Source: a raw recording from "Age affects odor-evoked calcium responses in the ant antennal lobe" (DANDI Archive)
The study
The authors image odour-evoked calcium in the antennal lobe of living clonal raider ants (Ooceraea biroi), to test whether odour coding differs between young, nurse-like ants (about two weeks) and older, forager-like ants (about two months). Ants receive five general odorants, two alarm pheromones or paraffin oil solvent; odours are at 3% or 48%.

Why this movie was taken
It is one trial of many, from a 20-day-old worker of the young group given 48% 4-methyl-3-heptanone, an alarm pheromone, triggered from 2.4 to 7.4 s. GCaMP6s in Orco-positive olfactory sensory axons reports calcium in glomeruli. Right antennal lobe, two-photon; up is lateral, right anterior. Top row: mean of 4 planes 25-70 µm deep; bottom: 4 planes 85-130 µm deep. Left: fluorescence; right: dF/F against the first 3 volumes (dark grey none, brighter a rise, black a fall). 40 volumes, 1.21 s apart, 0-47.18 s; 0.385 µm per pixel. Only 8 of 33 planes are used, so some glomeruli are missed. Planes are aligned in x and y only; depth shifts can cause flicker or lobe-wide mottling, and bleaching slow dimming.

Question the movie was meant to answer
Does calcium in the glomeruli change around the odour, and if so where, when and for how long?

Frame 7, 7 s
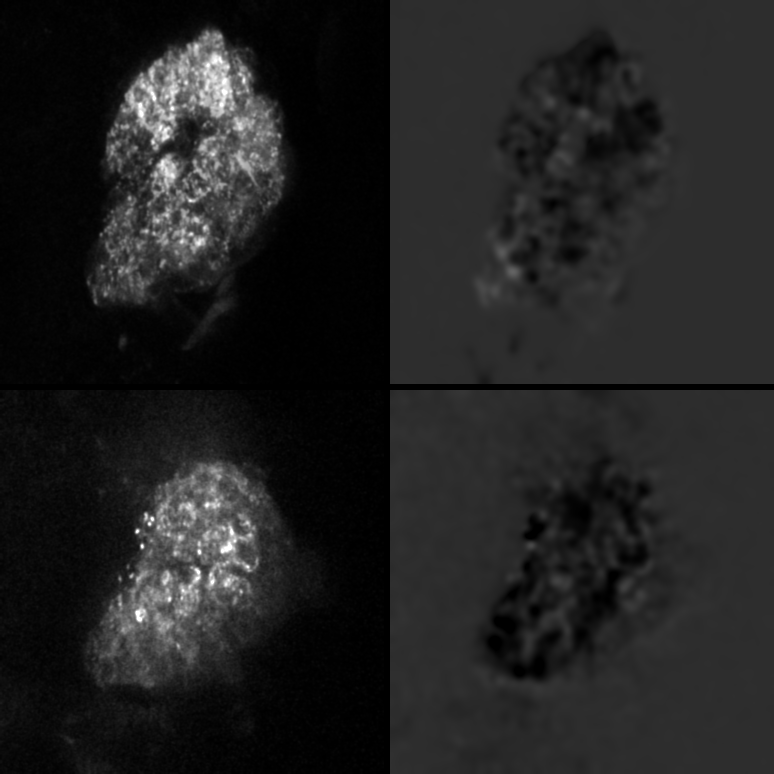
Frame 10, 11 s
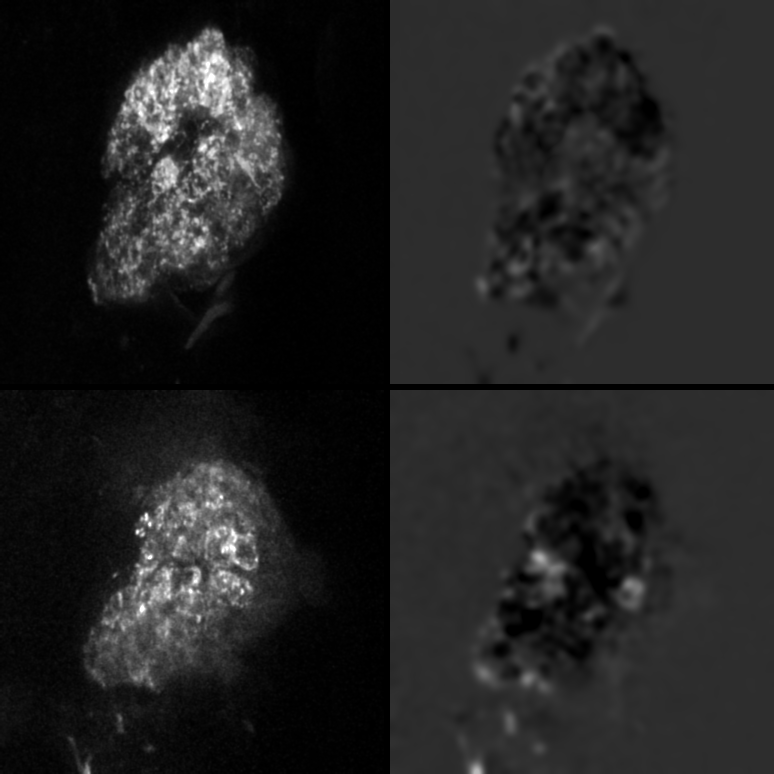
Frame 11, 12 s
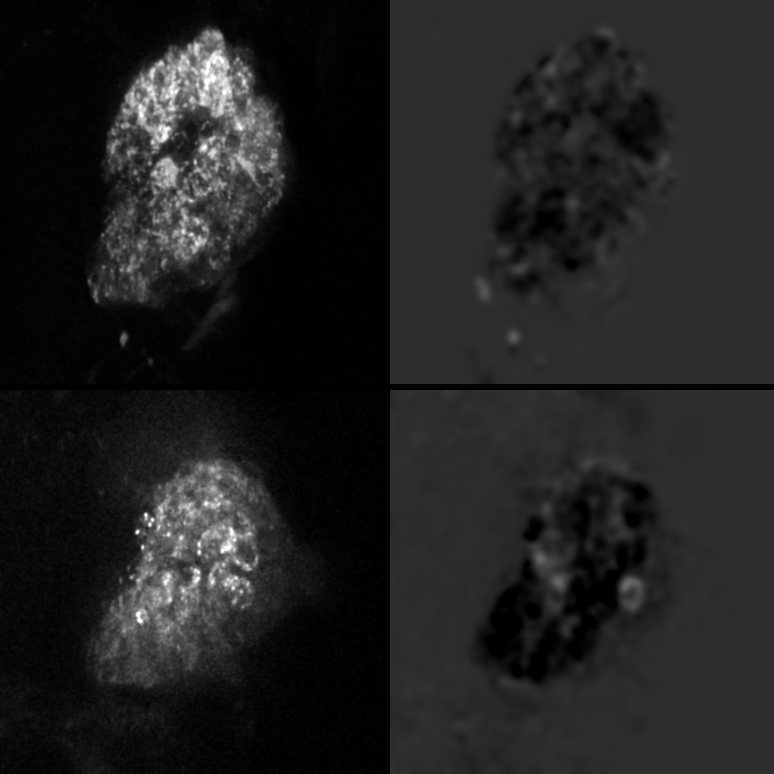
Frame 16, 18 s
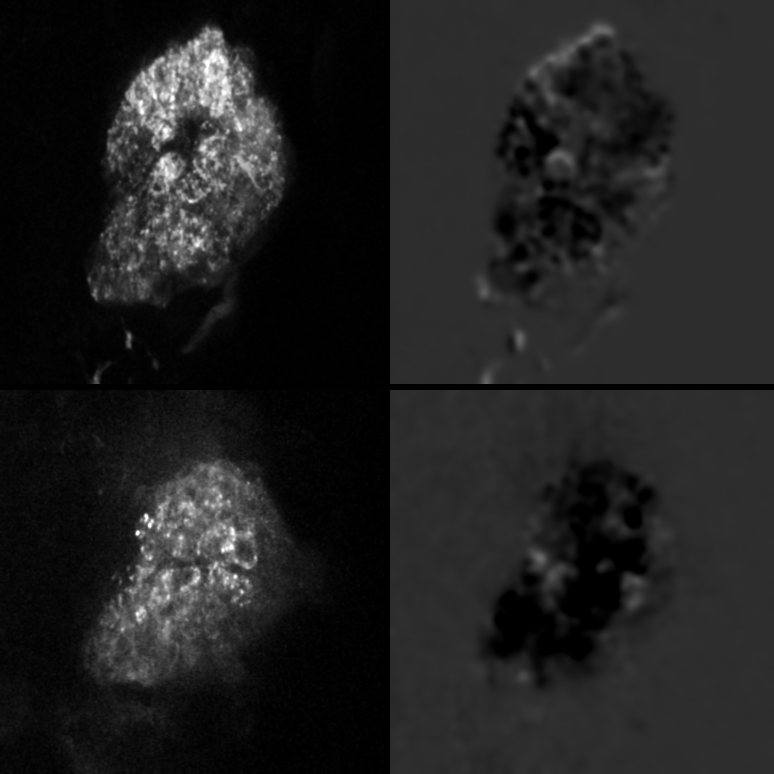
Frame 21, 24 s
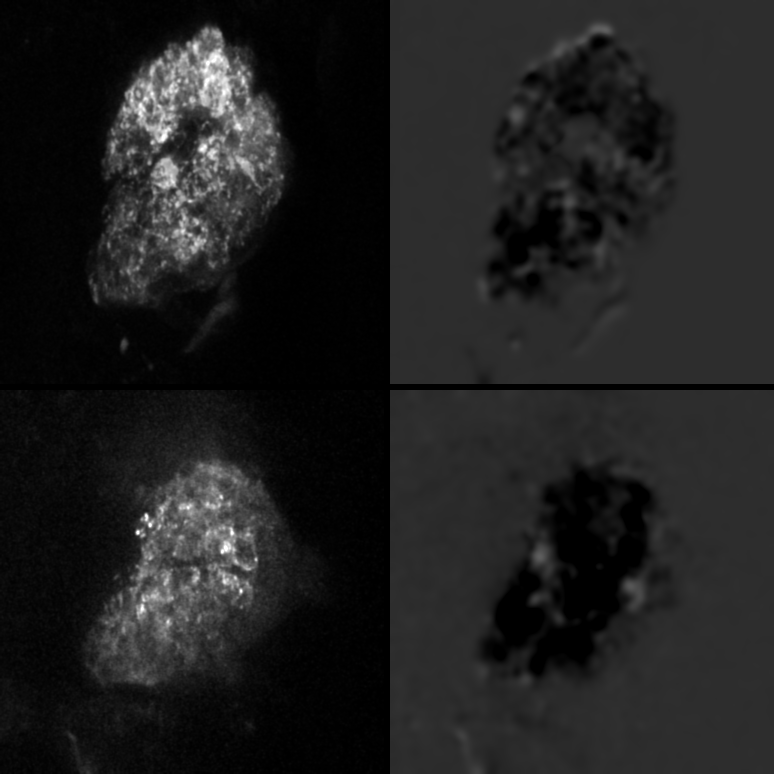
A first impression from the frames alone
One deep anterior glomerulus lights up as a ring around a dimmer core and holds its place. Seen: a faint patch at 7 s becomes a closed ring by 8 s, peaks near 11 s, and stays in the same place while the surrounding neuropil darkens and the medial edge flips between rise and dip. Established: Orco axons sharing a receptor converge on one glomerulus, and in other Hymenoptera their terminals concentrate in the outer shell. Inference: this is odour-evoked calcium in one receptor channel for 4-methyl-3-heptanone. The notes report that the same place rose in a second trial of this ant but not with 4-methyl-3-heptanol, so it may separate the ketone from the related alcohol.

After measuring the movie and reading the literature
One antennal-lobe spot answers an alarm ketone
In one young ant, a glomerulus-sized spot at the front edge of the smell centre brightened after an alarm ketone in 2 of 2 trials, the second blurred by depth drift, and not clearly in 1 trial of the related alcohol; the ring shape seen in the first trial did not repeat.

Tests this claim lacks: solvent trials, depth registration over all 33 planes, the third trial of each odour, and matching across ants. Everything below concerns one ant.

A young clonal raider ant was given the alarm ketone 4-methyl-3-heptanone while calcium was imaged in its olfactory axons. At the front edge of the deep slab a patch about 10 µm across, the size of a glomerulus, brightens from 7 s, reaches +40% at 11 s and is back at its starting level by about 31 s, while the lobe only dims. It holds the largest step among 282 overlapping disks, and sideways motion, saturation and repeated frames do not explain it. At 8.5 s the neighbouring tissue still looks as it did before the odour, so depth drift is a poor account of the onset.

The same place rises with the same latency in the repeat, so in 2 of 2 ketone trials, and none of 267 disks away from it reaches half its step in both. The repeat is weaker evidence than it looks: it has two clean baseline frames, depth drifts during the response, and an earlier depth jump alone raised the lobe-divided signal by 25%. I hold odour-evoked calcium at about 80%.

With the related alcohol the unit shows no clear step in the one trial available, while a ventral spot rises at frame 8. Moving the region over a wide grid did not change this. A weak late rise of 11%, exceeded by 7% of disks, cannot be excluded. Selectivity stands at about 55%. A single receptor channel is inference and was not tested.

The ring appears in one of two ketone trials. Here the centre rises 13% and the rim 36%, but the raw centre is not dim, and in the repeat the centre rises more than the rim at each alignment tried. Dividing by baseline, fixed bright puncta and averaging four planes 15 µm apart could produce it. Axons mainly in the outer glomerulus are reported for honeybees, not shown here.

The nearest opened paper is the source itself: the ketone activates a median of four regions in young ants, and the glomerulus PGa ignores the ketone. The ventral alcohol spot resembles PGa in tuning only. Figure 3 may plot this unit; the earlier defining paper was not open. Two other ants show anterior ketone rises, one strong and one weak, which cannot be matched.

What is left as new is a single candidate unit favouring one alarm component: an ordinary sparse pheromone response with a modest lead.

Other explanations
1. Depth drift bringing structure into the slab, about 15%. For: a fuller puncta outline appears at frames 7-8; lobe pattern correlation falls from 0.97 to 0.85 by frame 10; in the repeat a two-frame depth jump gave +0.25 lobe-divided, about three quarters of its ketone step, though those frames mis-registered by about 18 px; four neighbourhood components fit 77% of the unit's time course (two fit 13%), which may be drift or shared calcium. Against: frame 8 of this trial is depth-matched; same place and latency in both ketone trials; the alcohol trial also drifts (correlation to 0.70) without a comparable rise. 2. Spontaneous activity unrelated to odour, about 5%: same latency twice speaks against it; no solvent trial. 3. Ring made by baseline division, fixed bright puncta and averaging of 4 planes 15 µm apart: preferred for the ring, about 80%; the centre rises more than the rim in the repeat at three alignments, although differing depth could also hide a real shell there. 4. Alcohol null from a misplaced ROI: offsets of -8 to +16 px keep the alcohol step <=0.07; depth mismatch remains possible. 5. Long persistence: the raw rise is gone by about 31 s; the rest depends on dividing by a bleaching or drifting lobe.

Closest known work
Nearest opened: PMC11265976, the source paper, same data: sparse glomerular responses to the same ketone, and an alcohol-only glomerulus (PGa). Differs: averages over ants, no shell/core claim, no ketone-only unit named in the text read. Left as new: at most one candidate unit in one ant that favours the ketone. PMC10334690 (Hart 2023, Cell): tried, not in the open collection, so untested; the source paper cites it for PGb and PGa. PMC9941220 (opened by passage): both compounds trigger alarm, ketone repulsive, alcohol first attractive; no imaging. PMC2841603 (opened by passage): carpenter-ant projection neurons respond to aliphatic odours in glomerular sets; second-order cells, other odours. PMC4148592 (opened by passage): honeybee S. basiconica axon branches mainly in outer regions of glomeruli; anatomy only. PMC13733831 (abstract only): spontaneous activity in pupal clonal raider ants, not adult odour responses.

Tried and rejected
Ring as a shell of axon terminals: not repeatable. Regressing the unit on neighbourhood components: ambiguous. Correlating the unit with pattern match after frame 6: positive in all three trials (0.52, 0.32, 0.64), not the negative sign simple drift predicts, but both share slow trends, so not counted. First cross-trial alignment was about 4-8 px off locally; steps were repeated over an offset grid and held. Medial patch (168,155) as another response: flickers and is absent in the repeat, so treated as motion. Outside the unit the change maps of the two ketone trials barely agree (r = 0.16), so most other mottling is not odour response. Homology in other ants not pursued: planes and depth differ.

